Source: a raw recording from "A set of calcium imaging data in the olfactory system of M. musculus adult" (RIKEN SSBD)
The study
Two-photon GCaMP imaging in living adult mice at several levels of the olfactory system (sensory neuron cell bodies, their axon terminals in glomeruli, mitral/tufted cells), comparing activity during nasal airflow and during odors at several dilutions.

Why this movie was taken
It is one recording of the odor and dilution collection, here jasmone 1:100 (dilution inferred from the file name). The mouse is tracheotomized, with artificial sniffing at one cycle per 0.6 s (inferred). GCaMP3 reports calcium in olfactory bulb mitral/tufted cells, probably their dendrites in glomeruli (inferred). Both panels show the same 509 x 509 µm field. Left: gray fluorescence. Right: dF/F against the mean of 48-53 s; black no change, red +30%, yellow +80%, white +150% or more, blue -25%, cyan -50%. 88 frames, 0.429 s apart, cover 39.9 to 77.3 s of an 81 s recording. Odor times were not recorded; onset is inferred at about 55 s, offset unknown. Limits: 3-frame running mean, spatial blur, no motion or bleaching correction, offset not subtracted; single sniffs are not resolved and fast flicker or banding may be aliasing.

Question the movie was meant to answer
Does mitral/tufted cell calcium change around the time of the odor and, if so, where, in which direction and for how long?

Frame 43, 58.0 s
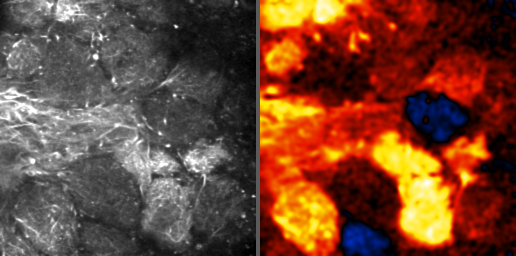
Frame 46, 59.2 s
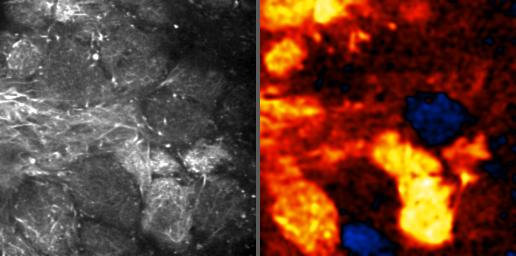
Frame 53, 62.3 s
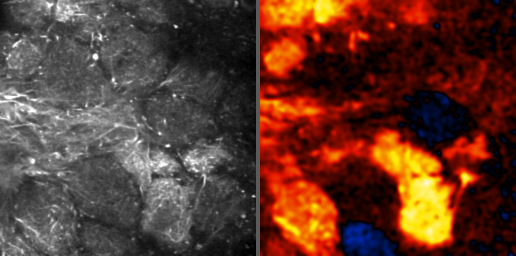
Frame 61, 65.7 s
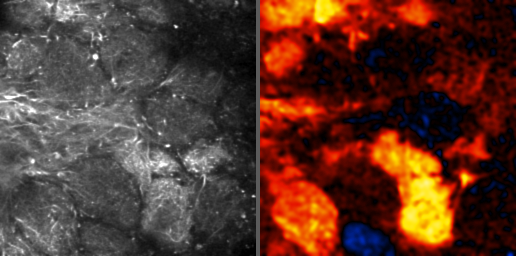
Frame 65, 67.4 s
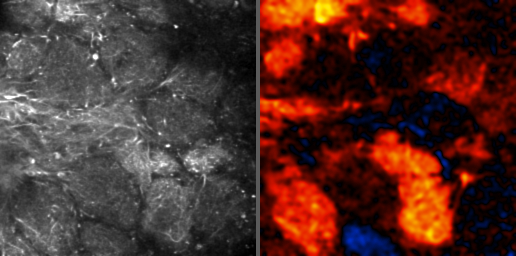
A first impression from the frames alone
A glomerulus that starts late, strengthens as the others collapse, then fades slowly. Seen: this glomerulus is near baseline while the main responders are already strong at 55.8-56.7 s. It emerges around 57.1 s, about 0.8 s behind the top-edge tissue in nearby rows, and reaches about 55-60%. When the main responders collapse at 67.4-68.3 s it climbs again to about 45%, then fades by 71.7-72.1 s. Inference: late, low-affinity or slowly arriving sensory input could explain the delay and tail but not easily the rise at odor end. Inhibition from early responders that is strongest at onset and lifted at offset could explain both. Scan delay could only postpone a fall. Notes report that the timing recurs in two repeat trials.

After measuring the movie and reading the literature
One late glomerulus brightens again as others fade
In all three recordings of one olfactory bulb field during jasmone, a single glomerulus (an odor-processing unit) lit up about a second after its neighbors, brightened again as they went dark, and faded about two seconds later than most; odor end was inferred and the cause was not tested.

The deciding tests could not be run: no sensory terminals, dilutions, drugs or valve times are available. What follows separates what is seen from what is inferred.

Seen: jasmone drives much of this field within one frame of onset, but one small glomerulus is late in 3 of 3 trials. It reaches half of its response at 56.7-57.1 s, against 55.9-56.1 s for a glomerulus in the same rows. Matching rows exclude scan order, and undoing the running mean keeps the lag. It peaks at +76-80%, above the reader's 55-60%.

When the strong responders collapse, it climbs from about 40% to 45-56%. An ROI drawn only from the onset of the other two trials gives +9 to +19 points, against a sustained-phase average near -6 and SD of about 4; Jasmone_8 is only just above its pre-odor maximum. Of 148 image blocks excited in all trials, four rise in all three, all in or touching this glomerulus; a finer grid gives 9 of 359, none elsewhere. Only 9 of 20 nearby blocks qualify, so the rise is uneven. Some blocks elsewhere ripple in step across trials at other times, probably sniff aliasing, but none in the target did. It reaches half-fall near 70.3 s, about two seconds after most others. Late start and tail are shared by a top-edge region; the rise is not.

Inferred: lag and tail could simply be slow input, which is documented at mitral/tufted dendrites, and a slow filter alone gives the lag approximately. The rise needs something more. Adding inhibition that follows any of five early responders improves the fit, and two suppressed glomeruli rise at the same moment in 3 of 3 trials. Yet the adjoining territory shows no release, no dip precedes the response, and any signal ending then would fit. My first models had the input one frame early; after correction, subtractive and divisive inhibition cannot be ranked. Thus the reader's inhibition idea is possible for the rise and unnecessary for the delay. The main rival is over-driven sensory neurons recovering as odor washes out.

Nearest in print is slow and prolonged glutamate input to mitral/tufted glomeruli; offset responses are known in juxtaglomerular cells and decrement responses in mitral/tufted units. New, as far as I could read, is the combination with a second rise in one glomerulus. The source paper was not available. This is one glomerulus in one field, and odor end is inferred from the collapse itself.

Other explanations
1. Sensory input itself has this shape, e.g. sensory neurons over-driven or antagonised at high odor and recovering at washout: about 30%. For: PMC8059884 finds slow, facilitating and prolonged glutamate input closely matching calcium, and suppression rarely in excited glomeruli. Against: no early transient as concentration passes upward, though a fast onset could hide it. Not testable without terminals or dilutions.
2. Slow, low-affinity or sorbed input with slow clearance only: about 8%. Explains lag and tail; fails on the rise.
3. Cellular rebound, or OFF-responding processes in the same region: about 10%. OFF juxtaglomerular cells exist (PMC3578271). The rise is in both halves but reaches the block criterion in only 9 of 20 nearby blocks, so this is not excluded.
4. Artefact: about 7%. Sniff/scan aliasing is the real worry: ripple common to all trials reached 16 of 359 blocks at frame 59. Against: 0 target blocks at five placebo times, and at the offset no excited block outside the target. A sniffing or airflow change at valve closure cannot be checked. Row scan, the 3-frame mean, neuropil and lateral shift do not explain it; focus only by proxy.

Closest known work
NEAREST: PMC8059884 (passages read). Same: slow-rising and prolonged odor responses in mitral/tufted glomeruli, with the pattern already in glutamate input. Left as new: a second rise at odor end in a late, lingering glomerulus; not described in the passages returned.
PMC3578271 (passages read): OFF responses in juxtaglomerular neurons, verified with several odor durations. Differs: single interneurons, not an already excited glomerulus rising again.
PMC6397952 (passages read): a subset of mitral/tufted units responds to concentration decrements. Differs: units and concentration steps, no glomerular imaging.
PMC8578712 (passages read): GABA-B block changes size but not inhalation-linked timing of glutamate input; argues against presynaptic inhibition setting the delay, on a sniff time scale.
PMC11908152 (passages read): inhibition model of non-monotonic glomerular output; temporal dynamics explicitly omitted.
PMC3610170 (passages read): in awake mice sniff bursts can cause apparent offset responses; sniffing here is artificial (inferred).
PMC8127944, PMC4672005 (passages read): no matching case in passages returned. PMC5517565: search terms not found. PMC6367436: abstract only, sparse strong lateral inhibition.

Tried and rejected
Row-time lag and 3-frame mean as cause of the delay: rejected. ROI selection as cause of the rise: rejected by leave-one-trial-out onset ROI. Neuropil bleed: rejected. Lateral motion: rejected; focus: no change by texture proxy, z not measured. General rise of excited tissue: rejected. Slow filter with adaptation as the whole account: fails on the rise. My own a check model conclusions on onset and on divisive inhibition: withdrawn, input was one frame early. The claim that delay needs inhibition: not supported. Uniqueness of late start and tail: rejected, a top-edge region shares them.

